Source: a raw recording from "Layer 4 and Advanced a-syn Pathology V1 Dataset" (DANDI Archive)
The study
Alpha-synuclein preformed fibrils, which seed Lewy-like aggregates, were injected into mouse primary visual cortex (V1), and neuronal calcium was imaged there in vivo. One cohort followed layer 4 activity 3-6 months after injection; another, Thy1-jRGECO1a mice at 11-13 months, examined an advanced stage of pathology.

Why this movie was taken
It is one of many runs in the advanced-stage cohort, a spontaneous activity run in live mouse 1232, 12 months after injection; no visual stimulus is listed. The file does not say whether this mouse received fibrils or was a control. Two-photon imaging of jRGECO1a, a red calcium indicator in excitatory neurons that brightens when they fire; it does not label aggregates. Left: fluorescence, fixed contrast. Right: same field, dF/F above each pixel's 30th percentile in this clip, 0% (black) to +33% (white); fine speckle is noise, embossed edges are tissue motion. The clip is a 59.6 s excerpt (150 frames, about 0.4 s apart) of a longer run taken at 10 Hz. Four raw frames are averaged per frame, with smoothing in time and space, so brief events are blurred. Frames were rigidly aligned (largest shift 6 px); bleaching is uncorrected. Scale not recorded; the picture may be rotated or mirrored. The excerpt was not chosen for its content and may be uneventful.

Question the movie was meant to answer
What spontaneous calcium activity, if any, occurs in this V1 field, where and when, and how does it compare between mice in the study?

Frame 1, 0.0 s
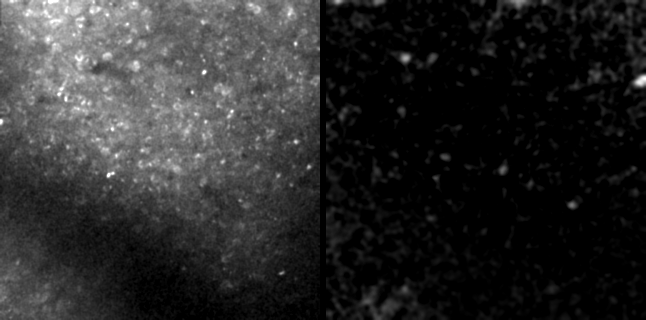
Excitatory neurons in the visual cortex of an old, living mouse are being watched for firing that arises without any listed visual stimulus. Each spike opens voltage-gated calcium channels, calcium binds jRGECO1a, and the cell brightens, then fades as calcium is pumped out. In Thy1-jRGECO1a mice the signal halves within about 0.1-0.2 s once a response ends [PMC6181368], so a loss between successive frames here can be ordinary decay. Faint rings, where cytosolic indicator surrounds a darker nucleus, mark some somata among diffusely glowing neuropil, the mesh of dendrites and axons. The broad dark band crossing the tissue is probably the shadow of an overlying blood vessel, whose haemoglobin absorbs light, so silence of single cells there would be uninformative. The small, very bright puncta may be unresponsive indicator trapped in lysosomes, as reported for jRGECO1a [PMC4846379], or age-related lipofuscin; they are not evidence of aggregates.

In other work, alpha-synuclein causes dendritic spine pathology [PMC5412764], and fibril-injected mice showed increased spontaneous firing in awake somatosensory cortex [PMC8643497]. This run offers one mouse's spontaneous activity for that comparison, with its treatment unknown.

At this moment the network is mostly quiet. A few isolated, roughly soma-sized spots stand above baseline, one clearly in the close-up and a stronger one at the field's edge, without a shared rise across the neuropil. Whether they are calcium transients, rather than noise or motion, depends on how they rise and decay.

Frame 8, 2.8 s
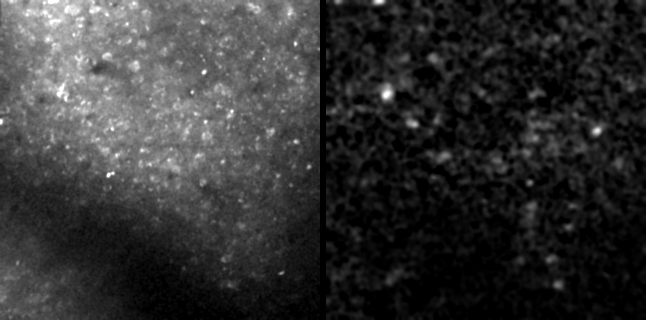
The network shifts from sparse, scattered firing to a weak, more widely shared rise in calcium. Until about 2.0 s the neuropil stays near baseline while individual spots come and go: the one at the field's edge fades within about 0.8 s, compatible with indicator decay, though its rise was not seen and motion is hard to exclude there.

The clearest event is in a soma-sized patch among the bright puncta near the upper left. It appears faintly at 2.0 s, strengthens at 2.4 s and is brightest at 2.8 s, and in the raw fluorescence a rounded profile fills just below two puncta that keep their places. This suggests a spike burst in one cell rather than noise or moving puncta. A neighbour above it brightens at 2.0-2.4 s, then fades as other spots appear.

From 2.4 s the surrounding neuropil rises too, by about 6% in mid-field and roughly half as much in the vessel shadow, where dim tissue is damped in the dF/F display. The isolated puncta show no matching change. This probably reflects shared synaptic drive reaching many dendrites and axons, as in spontaneous cortical events; a small focus shift remains possible.

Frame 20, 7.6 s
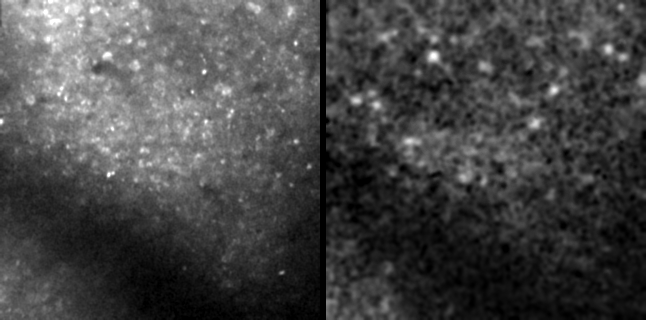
Excitatory neurons keep firing sparsely and mostly out of step until about 6.8 s, when the field is nearly quiet; calcium then rises across much of the tissue at once. One soma beside the small dark spot brightens strongly at 3.6 s, is fading by 4.4 s, and is bright again at 7.6 s, which suggests two separate spike bursts. The cell in the puncta patch fires again at 4.4-5.2 s, with the same compact raw profile and unmoved puncta, which supports spiking there. Two small sources well apart along the vessel shadow's border peak together at 4.8 s; only one returns, at 6.4 s, so any shared input is loose. A weak neuropil rise also passes from upper tissue at 4.4-4.8 s to tissue across the shadow at 5.6 s, either travelling activity or slight tilt.

By 7.6 s the neuropil has risen by about 9% in mid-field and almost as much in the vessel shadow, together with several soma-sized spots. Shared synaptic drive could explain this. However, isolated puncta dim by about 7% at the same time, although they should not follow calcium, so a focus shift probably contributes.

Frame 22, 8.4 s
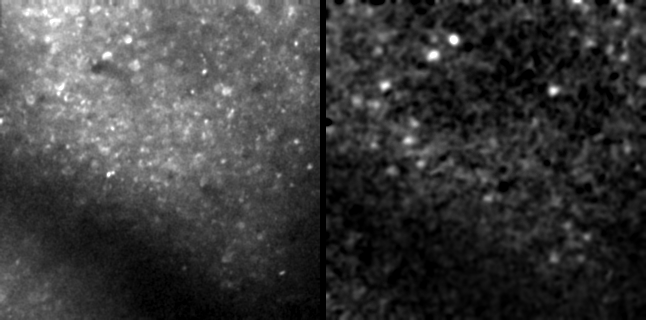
The shared calcium rise subsides while a few excitatory neurons stay active, so the network returns toward sparse firing. The neuropil peaks at 8.0 s and has fallen clearly by 8.4 s, as ending synaptic drive, with calcium cleared from dendrites and axons, could explain. However, isolated puncta are about 11-12% dimmer at 8.0-8.4 s, so the tissue was slightly out of focus during this rise, which weakens it as evidence for a network-wide event.

Individual cells follow different courses. In the puncta patch, a second body begins to fill at 8.4 s, just above the cell that fired earlier, so the patch probably holds at least two neurons. The soma beside the small dark spot stays bright throughout, suggesting continued spiking. Its neighbour rises faintly at 8.0 s and strongly at 8.4 s, and its raw fluorescence brightens too, so this is probably a new spike burst. A soma farther toward the right brightens by 8.0 s and is still strong at 8.4 s, whereas one just below it fades over 0.8 s, compatible with indicator decay. These staggered timings suggest only loosely coordinated firing.

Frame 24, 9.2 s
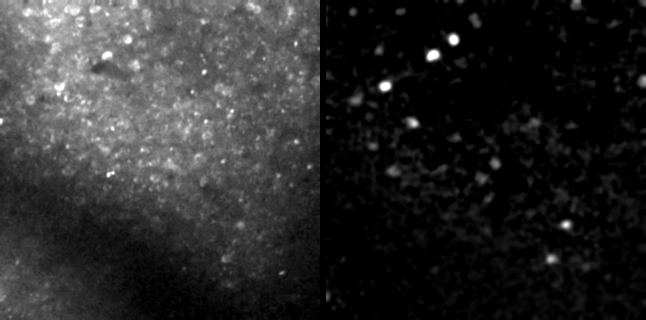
A small subset of excitatory neurons now fires strongly while the surrounding network goes quiet. The neuropil drops in steps to around baseline by 9.2 s, first in the tissue to the right of the active cells, so synaptic drive to most dendrites and axons has probably waned; puncta regain their brightness over the same interval, so return to focus may add to the drop. The two somata beside the dark spot stay bright, as repeated spiking would produce, since calcium from a single brief burst should already be fading.

The upper cell of the puncta patch climbs to a peak at 8.8 s, about 50% above baseline in raw fluorescence, and stays high at 9.2 s. Its filled outline differs from that of the lower cell seen earlier, so a second neuron's spike burst is the likely cause. A soma below it peaks at 8.8 s and begins to fade, and two cells near the vessel shadow's far end brighten together. Meanwhile, the cell farther right falls from its 8.0 s peak to baseline by 9.2 s, a loss this fast indicator can produce once firing stops.

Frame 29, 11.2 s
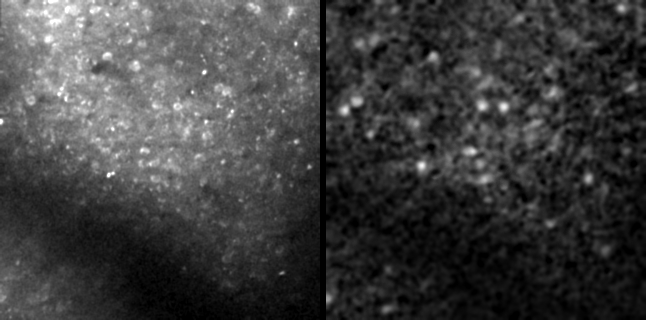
A strongly active trio of excitatory neurons winds down, and after about a second calcium begins to rise across much of the network, with a partly different set of cells standing out. The dark spot's upper neighbour and the puncta patch's upper cell drop sharply by 9.6 s, as do the pair near the shadow's far end, fast but within this indicator's decay, so their firing probably ended together. The soma beside the dark spot falls only to about half and holds roughly 20% above baseline through 11.2 s, so it probably kept spiking weakly.

From 10.4 s the mid-field neuropil brightens, then far more of the tissue by 11.2 s: about 10% in mid-field and about 8% in the vessel shadow. One mid-field soma appears by 10.8 s and its ring-shaped neighbour by 11.2 s, with another cell emerging near the shadow's border and the cell farther right active again. Isolated puncta do not change as they would with illumination or blood absorption, unlike at 7.6 s, so shared synaptic drive is now the stronger explanation, though a small focus shift is not excluded. The changing set of cells suggests that such events recruit varying subsets of neurons.

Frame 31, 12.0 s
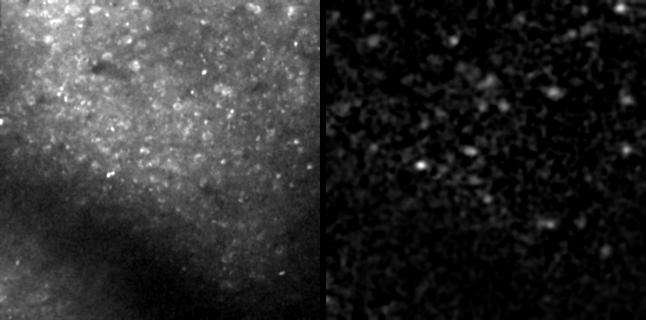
The shared calcium rise ends within about 0.8 s, but a few excitatory neurons outlast it. Neuropil signal drops partway by 11.6 s and returns close to baseline by 12.0 s, as expected if common synaptic drive has waned and dendrites and axons are clearing calcium. Most isolated puncta hold steady in the raw image, so a large focus shift is unlikely, though a small one could speed the fall.

Individual somata follow their own timing. The two mid-field neighbours fade in the order they appeared: the first is already dimmer at 11.6 s, while the ring-shaped one holds until then and is weak by 12.0 s. The cell by the shadow's border peaks at 11.6 s and remains bright as the neuropil empties, so it probably fired longer or more strongly. The cell farther right, which also fired near 8 s, peaks at 11.6 s, then dims, suggesting a second brief burst. These staggered peaks support loose recruitment rather than tight synchrony.

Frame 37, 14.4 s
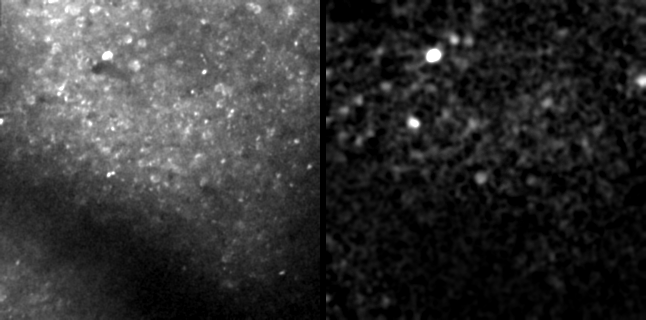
The network falls to its quietest state so far, then one excitatory neuron beside the dark spot fires strongly. Its soma is faint at 13.2 s, climbs at 13.6 s and is brightest by 14.4 s, while its dim raw profile fills into a bright, rounded body. This sustained climb in a stable cell probably reflects a spike burst, with calcium building up faster than it is cleared. A smaller source below it follows a similar course, as it did near 3 and 9 s, so the two probably share input.

The preceding drop, about 13% in mid-field neuropil from 11.2 to 13.2 s, also reaches tissue in and across the vessel shadow, but isolated puncta keep their brightness. A change in illumination or blood absorption would have dimmed both, so widespread loss of synaptic drive is the better explanation. Neuropil calcium then recovers at 14.0-14.4 s, after the soma began, and its upper neighbour and a ring-shaped cell near the shadow's border join, as returning shared drive would produce.

The border cell fades progressively from 11.6 to 12.8 s, a course that fits indicator clearance.

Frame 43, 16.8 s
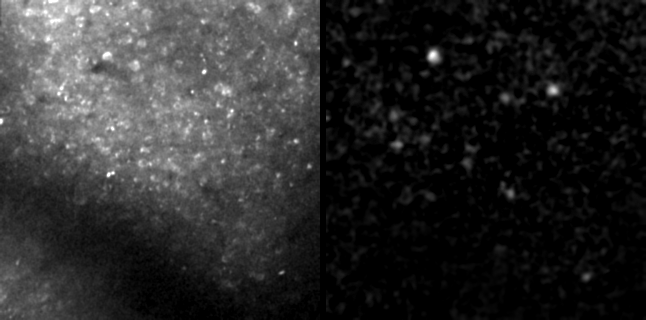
One excitatory neuron beside the dark spot keeps its calcium high for about two seconds while its companion drops out. The soma stays above the display ceiling from 14.4 to 16.4 s and is clearly dimmer by 16.8 s, in raw fluorescence too. Continued spiking is likely, although the clipped signal could hide a decline; with so fast an indicator, one early burst alone would be an unlikely cause. The smaller source below fades over about 0.8 s, as expected once firing stops, so any input the two shared did not sustain both.

Other cells take brief, staggered turns: a mid-field source appears at 14.8 s, peaks at 15.2 s and fades, another peaks at 16.4 s, and the cell farther right fires again at 16.8 s. Neuropil stays weakly raised until about 16.0 s, then falls steeply. Waning synaptic drive fits, since the tissue hardly moves and isolated puncta do not dim; the bright soma's decline at the same time is therefore probably calcium clearance as its own firing ends.

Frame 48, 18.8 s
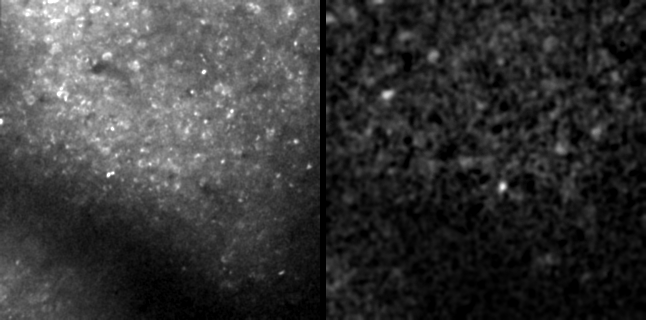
The network sinks into its deepest quiet at 17.6 s, then calcium rises broadly by 18.8 s while a few neurons keep their own timing. The soma beside the dark spot fades to a faint trace by 17.6 s, recovers through 18.0-18.4 s and dims again by 18.8 s. Its recovery begins while the neuropil is still near its low, and its final decline runs against the neuropil's rise, so a second, smaller spike burst is likely. The cell farther right dims from 17.2 s and is lost by 18.0 s, compatible with indicator clearance after firing stops.

The small source near the shadow's border that fired at 4.8 and 6.4 s reappears at 18.4 s and strengthens at 18.8 s. In the puncta patch, the lower cell brightens at 18.8 s, with the profile it had at 2.8 and 4.8 s, so renewed spiking is likely.

The neuropil swing, about 11% from 17.6 to 18.8 s, includes tissue beneath and across the vessel shadow, yet isolated puncta do not follow it. Changed illumination or blood absorption would move both, so waning and returning synaptic drive is the better explanation, though a small focus shift is not excluded.

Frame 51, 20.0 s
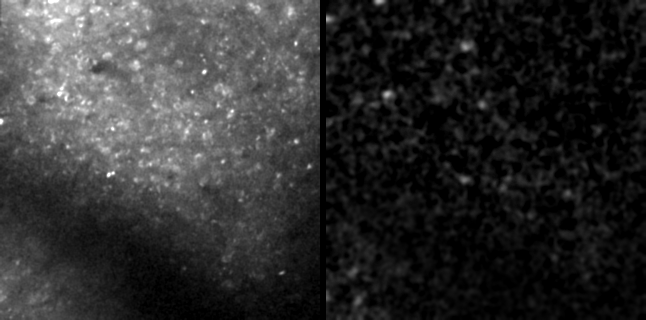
The network slides back toward sparse firing as calcium in the neuropil falls in steps to near baseline by 20.0 s, while a few excitatory neurons keep their own timing. Upper and mid-field tissue falls before tissue beneath and across the vessel shadow. Waning synaptic drive is plausible; the isolated puncta also dim slightly, so a small optical part is possible.

The lower cell of the puncta patch strengthens sharply at 19.2 s, holds through 19.6 s and dims by 20.0 s. It stays bright as the surrounding neuropil empties, and its filled raw profile sits beside puncta that keep their places, so a spike burst followed by calcium clearance is likely. A soma beyond the dark spot appears faintly at 19.2 s, climbs by 19.6 s and persists, probably a new, weaker burst. The soma beside the dark spot is lost by 19.2 s.

The small source by the shadow's border roughly halves by 19.2 s and is nearly gone by 19.6 s, the decay expected when firing stops.

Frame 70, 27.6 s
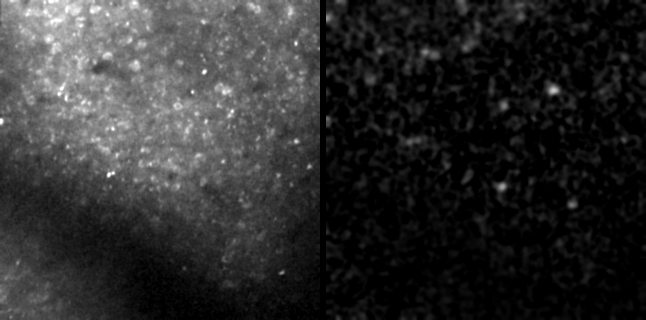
The network passes through one stronger episode and then returns to sparse, alternating activity. The soma beside the dark spot fires again from 20.4 s; by 21.2 s its calcium exceeds the display ceiling and its raw profile fills into a bright, rounded body. Its upper neighbour and the surrounding neuropil rise too. This rise stands out most in the tissue below the pair, so local synaptic drive is plausible. By 22.4 s neighbour and neuropil have fallen while the soma stays high, so it probably kept spiking or fired a larger burst; a smaller signal lasts to about 24.0 s and is gone by 24.8 s.

Activity then appears elsewhere. The cell farther right peaks at 24.4, 26.0 and 27.6 s with near-baseline gaps, suggesting three separate bursts. Two small sources well apart along the shadow's border brighten together at 25.2 s, as they did at 4.8 s, so they may share input; only one returns at 27.6 s. That one is active with the cell farther right at 27.6 s, so a focus shift swapping the two is unlikely. The upper cell of the puncta patch fires at 26.4 s and is lost by 27.6 s, leaving scattered, weakly active sources.

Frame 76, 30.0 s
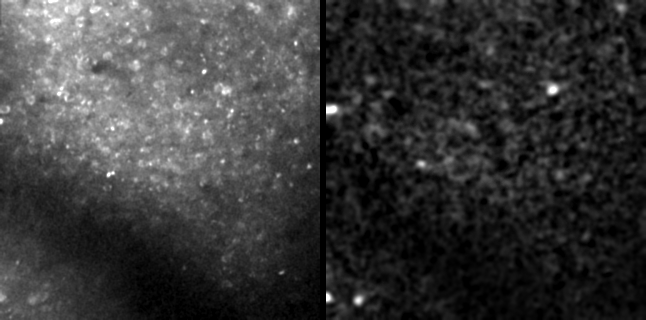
A small group of excitatory neurons fires nearly together out of quiet, and activity then passes to other cells as neuropil calcium slowly rises. Two adjacent somata, on the outer side of the upper-left puncta patch, brighten abruptly at 28.8 s and peak by 29.2 s, as spike bursts would produce; the patch's lower cell builds more weakly through 29.6 s. The pair dims from 29.6 s, one cell before the other, and is almost gone by 30.0 s, at the pace of indicator decay. Shared input probably recruits them loosely. A ring-shaped cell at the field's edge rises from 29.6 s and is strong at 30.0 s, probably the next to fire, though motion is hardest to exclude there.

Across the vessel shadow, another source climbs from 28.8 s and peaks at 29.6 s, showing that tissue there is also active. The cell farther right fades after 27.6 s, then returns by 29.6 s and strengthens, fitting separate bursts. From 28.4 to 30.0 s neuropil rises by about 4%, in mid-field and shadow alike. Growing synaptic drive is plausible, but the isolated puncta may brighten slightly too, so an optical contribution is less easily excluded than at 11.2 s.

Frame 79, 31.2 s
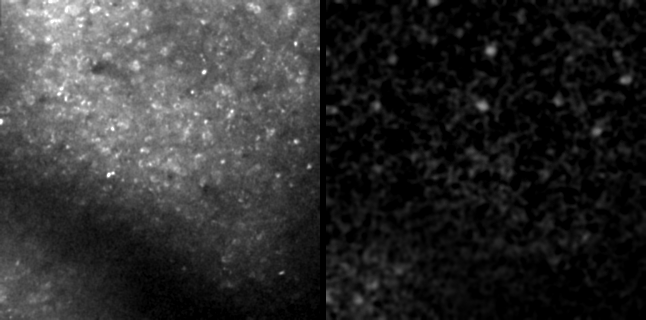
Firing gives way from one set of excitatory neurons to another as the neuropil's slow rise reverses. The cell farther right dims by 30.4 s and reaches baseline by 30.8 s, in raw fluorescence too. A small mid-field source holds through 30.4 s, then fades by 31.2 s. Both courses fit calcium clearance after a burst.

Two other mid-field somata emerge faintly at 30.8 s and strengthen by 31.2 s, while the neuropil around them empties, so their rise is probably modest new firing rather than a field-wide brightening. The ring-shaped cell at the field's edge peaks at 30.4 s and fades gradually by 31.2 s, as a real transient would.

Across the vessel shadow, the bright source declines stepwise from its 29.6 s peak and is largely lost by 30.4 s, which fits this fast indicator once firing stops. The neuropil there stays raised while the main field falls. Activity persisting longer on that side, or a slight tissue tilt, could explain the difference.

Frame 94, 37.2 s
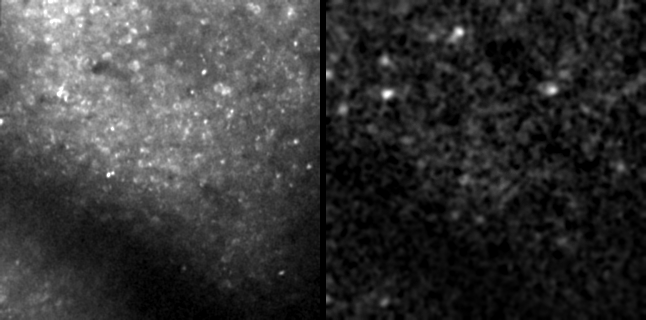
The network goes from sparse firing through a spell of separate bursts, a quiet in the main field near 36.0 s, and a renewed rise. The mid-field pair is gone by 32.0 s, so their firing was brief. By 33.2 s the soma beside the dark spot fires together with a soma directly above it, a different neighbour from before, and with one of the outer pair from 28.8 s; they are no longer prominent by 34.4 s. The two distant sources along the shadow's border are co-active again at 33.6-34.4 s, which fits recurring shared input. A soma at the field's upper-left corner brightens at 34.4 s, dims at 35.2 s and is gone by 36.0 s. Another, beyond the shadow's far end, peaks at 35.2 s and fades similarly.

The lower cell of the puncta patch fires at 34.4-35.2 s and again at 37.2 s, each time with the same filled profile, so spiking is likely. As mid-field neuropil empties at 36.0 s, tissue across the shadow rises; the rise peaks there at 36.4 s, reaches the shadowed tissue by 36.8 s, and covers upper and mid-field tissue at 36.8-37.2 s. Calcium activity may be travelling, though slow tilt could mimic this. By 37.2 s the cell farther right fires again.

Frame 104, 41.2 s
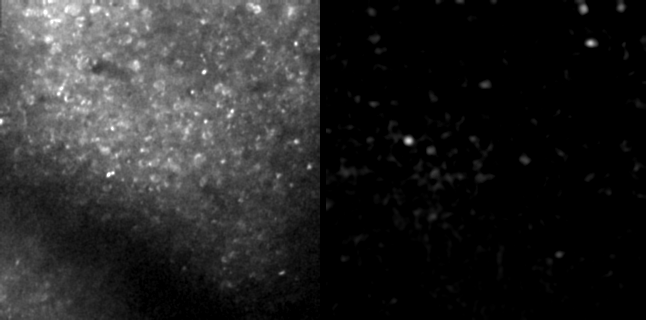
Excitatory neurons fire in brief, staggered turns until the field drops to one of its quietest states. The cell farther right peaks at 37.6 s and fades gradually to about a third by 39.2 s, slower than the indicator alone, so some spiking probably continued. Across the vessel shadow, a source strengthens by 38.0 s, persists at 38.4 s and is gone by 39.2 s, so tissue there has transients of its own.

A mid-field soma flares strongly at 39.2 s and is lost by 40.0 s. Spiking is possible, but isolated puncta are 16-20% dimmer from 38.4 to 39.6 s and embossed edges appear, so motion and defocus may contribute to this and other flares then. Separate cells are active at 40.0 s, including one near the shadow's border.

Neuropil in the lower mid-field stays raised at 38.0-40.4 s, even as upper tissue darkens at 40.0 s, suggesting local synaptic drive or tilt. By 41.2 s the whole field has fallen, shadow included, but puncta, back in focus by 40.4 s, keep their brightness, so this quiet is probably a real loss of drive. A few compact sources still stand out, so firing has not stopped entirely.

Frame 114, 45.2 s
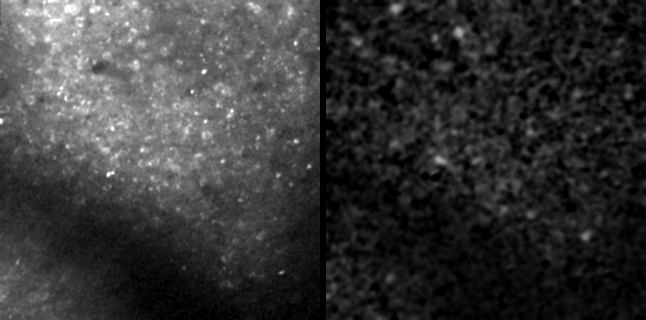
The network comes out of its deep quiet with a slow, widespread rise in calcium but only weak, scattered recruitment of excitatory neurons. At 42.0 s two compact sources in the upper-right corner persist, one stronger, while nearly everything else is dark; both fade over the next 0.4-1.2 s as the neuropil rises. They probably kept firing through the quiet.

Neuropil recovers first in upper and mid-field tissue, by 42.4 s, and about a second later beneath and across the vessel shadow; it is broadest at 45.2 s, about 10% above its low in mid-field. Isolated puncta do not brighten with it, so returning synaptic drive is more likely than an optical rebound.

A small cluster near the shadow's border flares at 43.2 s and is lost by 44.0 s, compatible with a brief burst. A cell by the shadow's lower end is bright at 44.0-44.4 s, then gone, while another above it emerges at 45.2 s. Above the dark spot, one source lasts from 42.4 s onward, suggesting repeated spiking, and is joined by a stronger neighbour at 45.2 s. A mid-field flare then has a dark edge beside very bright puncta, so motion may explain it.

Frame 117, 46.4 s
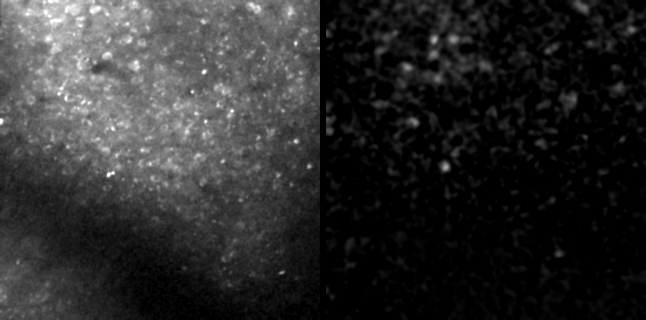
Calcium in the neuropil empties from most of the field, while a cluster of excitatory neurons around the dark spot becomes the main site of activity. The broad rise holds through 45.6 s, falls by 46.0 s and is near baseline at 46.4 s in mid-field and in the vessel shadow, but less fully in the upper tissue around the cluster. Isolated puncta do not dim with it, so ending synaptic drive is more plausible than an optical change.

The stronger source above the dark spot peaks at 45.6 s and dims by 46.0 s, as calcium clearance would produce. By 46.4 s several neighbours stand out, and a rounded body beside the spot also brightens in raw fluorescence. This local rise runs against the field-wide fall while the tissue hardly moves, so shared local input probably recruited the cluster.

Another mid-field source, farther right, peaks at 45.6 s and is gone by 46.4 s, suggesting a brief burst. The flare I attributed to motion becomes compact and loses its dark edge, but its slight displacement leaves open motion or a neighbouring cell's firing.

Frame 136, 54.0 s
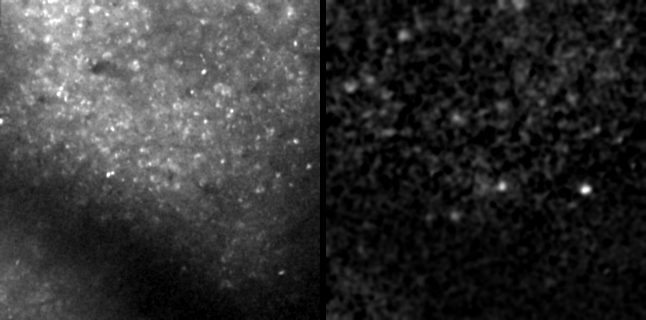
Excitatory neurons pass from local activity around the dark spot, through another quiet, into scattered bursts in which two distant cells again become active together. At 47.6 s most of the field empties, but two sources above the dark spot persist and the upper cell of the puncta patch fires, in raw fluorescence too, so some firing continues.

By 48.8 s the two compact sources near the shadow's border, well apart, are strong. One is largely gone by 49.6 s; the other declines slowly until about 51.2 s, so it probably kept spiking. Both return from 52.8 s and stay active at 54.0 s. With 4.8, 25.2 and 34.0 s this makes five coincidences, far closer than chance alignment of their records would give, so shared input or a direct connection is likely, although each can lag and one can fire alone.

Between these episodes, the cell farther right fires at 49.2 and 52.4 s. The soma beside the dark spot peaks at 52.4 s, then a cell nearer the field's left edge, one of the outer pair from 28.8 s; the first is gone by 54.0 s. Neuropil rebounds first in upper tissue, by 49.2 s, and last across the shadow, by 50.4 s, as travelling activity or slow tilt could produce.

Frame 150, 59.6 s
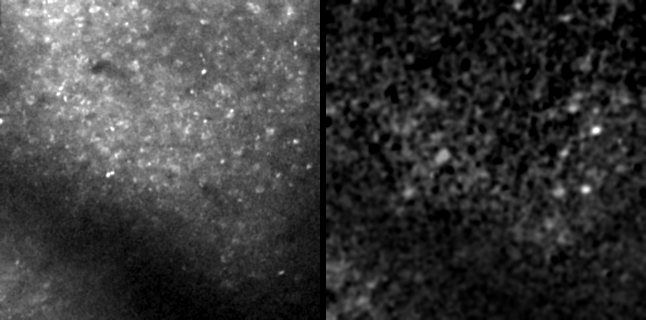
Excitatory neurons pass through another quiet, then calcium returns unevenly with a new mix of active cells. By 54.8 s the two distant co-active sources are gone and the whole field is dark, shadow included. Isolated puncta do not dim, so waning synaptic drive is more likely than an optical change. One mid-field soma still stands out, then is lost by 56.0 s, so firing had not stopped entirely.

Embossed texture at 56.8 s marks motion, so brief sources then are uncertain, but a soma below the puncta patch rises at 57.6 s, peaks at 58.0 s in raw fluorescence too and is nearly gone by 58.8 s, compatible with a short burst. From 58.8 s a source farther right emerges and is strong by 59.6 s, joined by neighbours. Neuropil rises most across the shadow, less in mid-field and least in upper tissue while puncta hold steady; activity spreading from that side, or tilt, could explain this.

One of the distant pair returns without its partner, so their coupling is not obligatory. The excerpt thus supports sparse, staggered firing of single cells on top of shared calcium swings in the neuropil.

